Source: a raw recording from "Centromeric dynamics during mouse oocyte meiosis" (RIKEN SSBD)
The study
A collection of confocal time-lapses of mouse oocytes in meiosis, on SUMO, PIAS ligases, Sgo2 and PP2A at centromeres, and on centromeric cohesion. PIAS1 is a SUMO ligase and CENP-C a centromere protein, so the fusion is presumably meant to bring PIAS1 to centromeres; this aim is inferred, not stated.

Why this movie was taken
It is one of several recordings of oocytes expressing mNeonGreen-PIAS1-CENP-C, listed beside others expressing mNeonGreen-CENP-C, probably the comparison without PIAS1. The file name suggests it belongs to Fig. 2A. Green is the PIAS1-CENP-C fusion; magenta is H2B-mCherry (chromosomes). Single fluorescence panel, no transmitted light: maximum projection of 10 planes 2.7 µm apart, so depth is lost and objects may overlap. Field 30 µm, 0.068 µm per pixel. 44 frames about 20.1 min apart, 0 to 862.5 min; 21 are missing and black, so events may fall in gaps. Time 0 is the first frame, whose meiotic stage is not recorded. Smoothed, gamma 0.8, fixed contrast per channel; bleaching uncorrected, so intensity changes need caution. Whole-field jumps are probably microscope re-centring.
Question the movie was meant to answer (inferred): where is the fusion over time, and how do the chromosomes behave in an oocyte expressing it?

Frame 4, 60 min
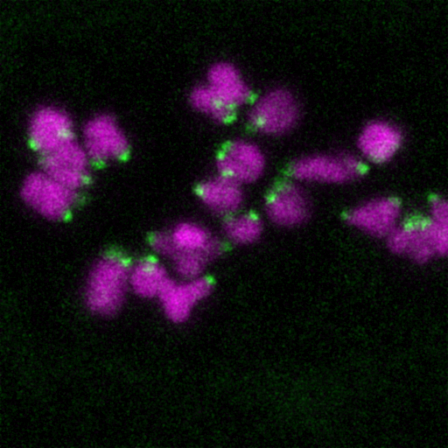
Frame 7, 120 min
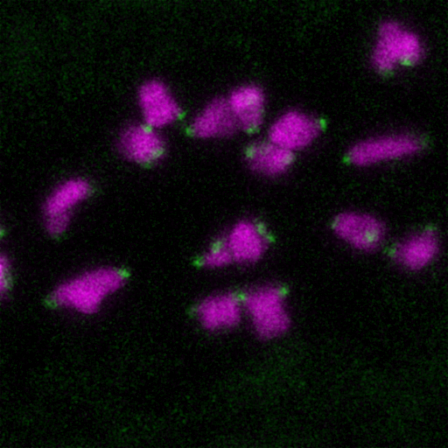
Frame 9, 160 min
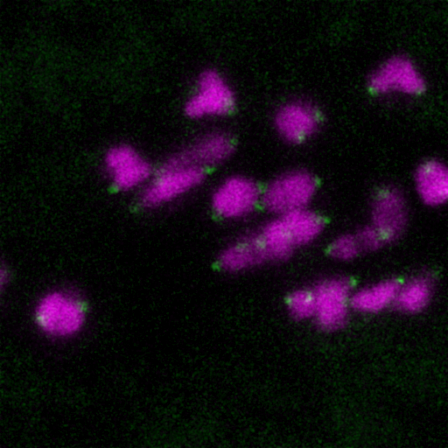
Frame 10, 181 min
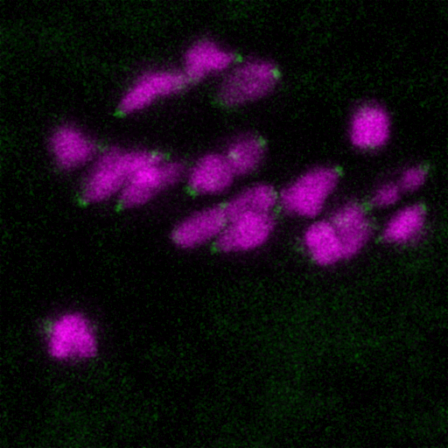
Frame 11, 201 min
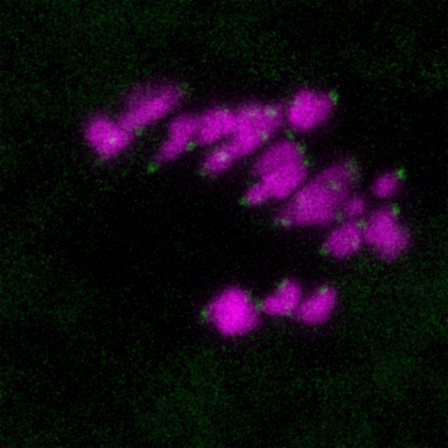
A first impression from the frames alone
PIAS1-CENP-C leaves centromeres during prometaphase I while cytoplasmic fusion persists. Seen: strong chromosome-tip foci at 60 min weaken steadily, to about a quarter by 281-321 min. This happens before any visible division. A diffuse haze remains and is easier to see late. Earlier notes measured a much smaller loss in CENP-C-only recordings. Established: CENP-C normally stays at centromeres through meiosis, and SUMO chains can recruit extraction or degradation factors. Inference: the tethered ligase may SUMOylate itself or its neighbours and so promote its own eviction, a self-limiting tether. Bleaching should also dim the haze, although haze can be replenished by translation or come from a deeper focal plane.

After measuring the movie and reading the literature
PIAS1-CENP-C fades from centromeres before division
In mouse eggs, a centromere protein fused to the SUMO-attaching enzyme PIAS1 faded from centromeres before the first division in 3 of 3 recordings measured, while the same protein without PIAS1 faded much less in 3 of 3 comparison recordings; the cause was not tested.

The tests that would show why the fusion leaves, a ligase-dead version, SUMO or p97 inhibition, FRAP and staining of endogenous CENP-C, cannot be run on these movies. What follows is a finding about localisation, not mechanism.

CENP-C is normally a stable centromere protein. Fused to the SUMO ligase PIAS1, its centromere signal faded before the first division in 3 of 3 oocytes measured. In L25 the noise-subtracted signal was 9% of its 60 min value at 281 min and 7% at 321 min, with bivalents intact, more than the "quarter" lost to view by the first reader. Weak foci remain to about 461 min. Injected spots down to 11% of starting brightness were mostly recovered, and H2B sharpness was flat.

CENP-C alone did not fade comparably in 3 of 3 oocytes. In windows chosen before division and mostly free of clipping, loss per 100 min was 0.98, 0.55 and 0.26 with PIAS1 and 0.05, 0.04 and 0.09 without. The groups separate under four other analyses, but with the 40 brightest foci the slowest PIAS1 oocyte (0.21) nearly meets the fastest control (0.17). L25 is the steepest of the three. Three against three gives p = 0.1 at best.

Could the data handling produce this? The projection merges foci and hides depth, but crowded CENP-C plates keep their foci. Partial clipping in L4 and L10 may conceal some control loss; L14 has few clipped pixels after 180 min and stays flat. Bleaching is unlikely, because two controls share date, interval and plane number with L24 and L25, and L5, imaged more often, fades more slowly. Laser power and expression level are unrecorded.

Several measurements oppose neat explanations. Haze rises in two control oocytes that keep their foci and falls in L5, so it is not evidence of eviction. In L5, chromatin-arm green falls before the foci, as if a reserve ran down; but L14 loses arm green faster and keeps its foci, so that is not sufficient. The PIAS1 oocytes also divide, while no anaphase is seen in control frames to 742-873 min; late stages are unmatched.

The nearest paper opened, PMC6981222, shows CENP-C leaving human centromeres when SUMO is not trimmed. What is left as new is the fading of this fusion in oocytes. Self-eviction remains possible, at about 0.2-0.25. The source paper could not be opened and may show the fading itself. One practical point: late effects in these oocytes need not come from PIAS1 still sitting at centromeres.

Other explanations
1. Self-SUMOylation and eviction (first reader). For: loss of SENP6 hyper-SUMOylates CENP-C and strips it from human centromeres without lowering its cellular level (PMC6981222). Against: nothing here reads SUMO or ligase activity; the haze does not behave as an eviction product. About 0.25.
2. Weakly held, exchangeable or short-lived fusion. For: PIAS1-specific; L5 arm green falls first. Against: L14 arm green falls faster with stable foci; no turnover data. About 0.45.
3. Bleaching. Against: CENP-C L4 and L10 share date, interval and plane number with L24/L25 and keep 0.83-1.03 at 270-330 min; L5, imaged more often (15 v 20 min), fades slower. Laser power unrecorded, so not closed. About 0.05.
4. Projection, averaging, clipping, display. Max projection cannot show depth and merges overlapping foci; crowding also occurs in CENP-C plates, where foci stay. H2B sharpness and injection argue against defocus or lost sensitivity. Against my reading: CENP-C controls are partly clipped (L4 13-59 pixels from 241 to 361 min; L10 137 at 60 min, then under 20), which can hide some control loss; L14 has few clipped pixels after 180 min and stays flat. About 0.05 for explaining the whole difference.
5. Expression level or gain. Contrast is set per movie; not excluded. About 0.15.
6. Different meiotic progress. PIAS1 oocytes divide (L25 321-421, L24 421-481, L5 391-421 min); no anaphase seen in the CENP-C-only frames viewed to 742, 822 and 873 min (many frames missing). Late times are unmatched, but the loss is already large while both groups have bivalents.
7. Whole-centromere loss, endogenous CENP-C included: untestable here.

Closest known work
NEAREST: PMC6981222 (opened, passages). SENP6 loss in human cells hyper-SUMOylates CENP-C and CENP-I and removes CENP-C, CENP-T and CENP-A from centromeres, with CENP-C and CENP-A cell levels kept. Same: CENP-C leaves centromeres. Differs: protease removed rather than ligase added, cultured cells, SUMO measured there and not here. Left as new: a PIAS1-CENP-C fusion fading in meiosis I of mouse oocytes (3 of 3), mechanism open.
PMC6726658 (opened, passages): SENP6 knockdown depletes CENP-C and other CCAN proteins from chromatin; poly-SUMO does not destabilise them. Same differences.
PMC10172491 (opened, passages): review; poly-SUMO with p97 removes the CCAN. No tethered PIAS1-CENP-C in the passages read.
PMC13679647 (opened, passages): mNeonGreen-CENP-C in mouse oocytes without alignment or segregation defects; same tag and cell, no PIAS1.
PMC8629431 (opened, passages): CENP-C DNA-binding sequence tethers TEV protease in mouse oocytes; loss of the tether not mentioned in the passages read.
PMC6892545 (abstract only): yeast Ulp2 at the inner kinetochore prevents hyper-sumoylation.
PMC5222697 (abstract only): worm oocyte PIAS/GEI-17 auto-sumoylates; no CENP-C eviction in the abstract.

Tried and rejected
- Haze as evidence of eviction: rejected; rises in CENP-C L4 and L10 with stable foci, falls in PIAS1 L5.
- Arm-pool depletion as a sufficient cause: tested in a check and not supported, since L14 loses arm green faster than L5 and keeps its foci. I had leaned on L5 alone.
- Bleaching and defocus as main causes: argued against by same-date controls and flat H2B sharpness.
- Low sensitivity: rejected by injection.
- Fits from 60 min overstated L24 (0.71 v 0.55 in the clipping-poor window) and include frames with clipped pixels; a check replaces them.
- A "more than eightfold" contrast between L24 and every control was wrong from the a check fits (0.714/0.090 is 7.9); withdrawn.
- Peak counts above 6 SD were unstable and dropped. A check failed in the script; only a check is used. L14's chromatin mask failed in early frames in checks, so it was fitted from 150 min.

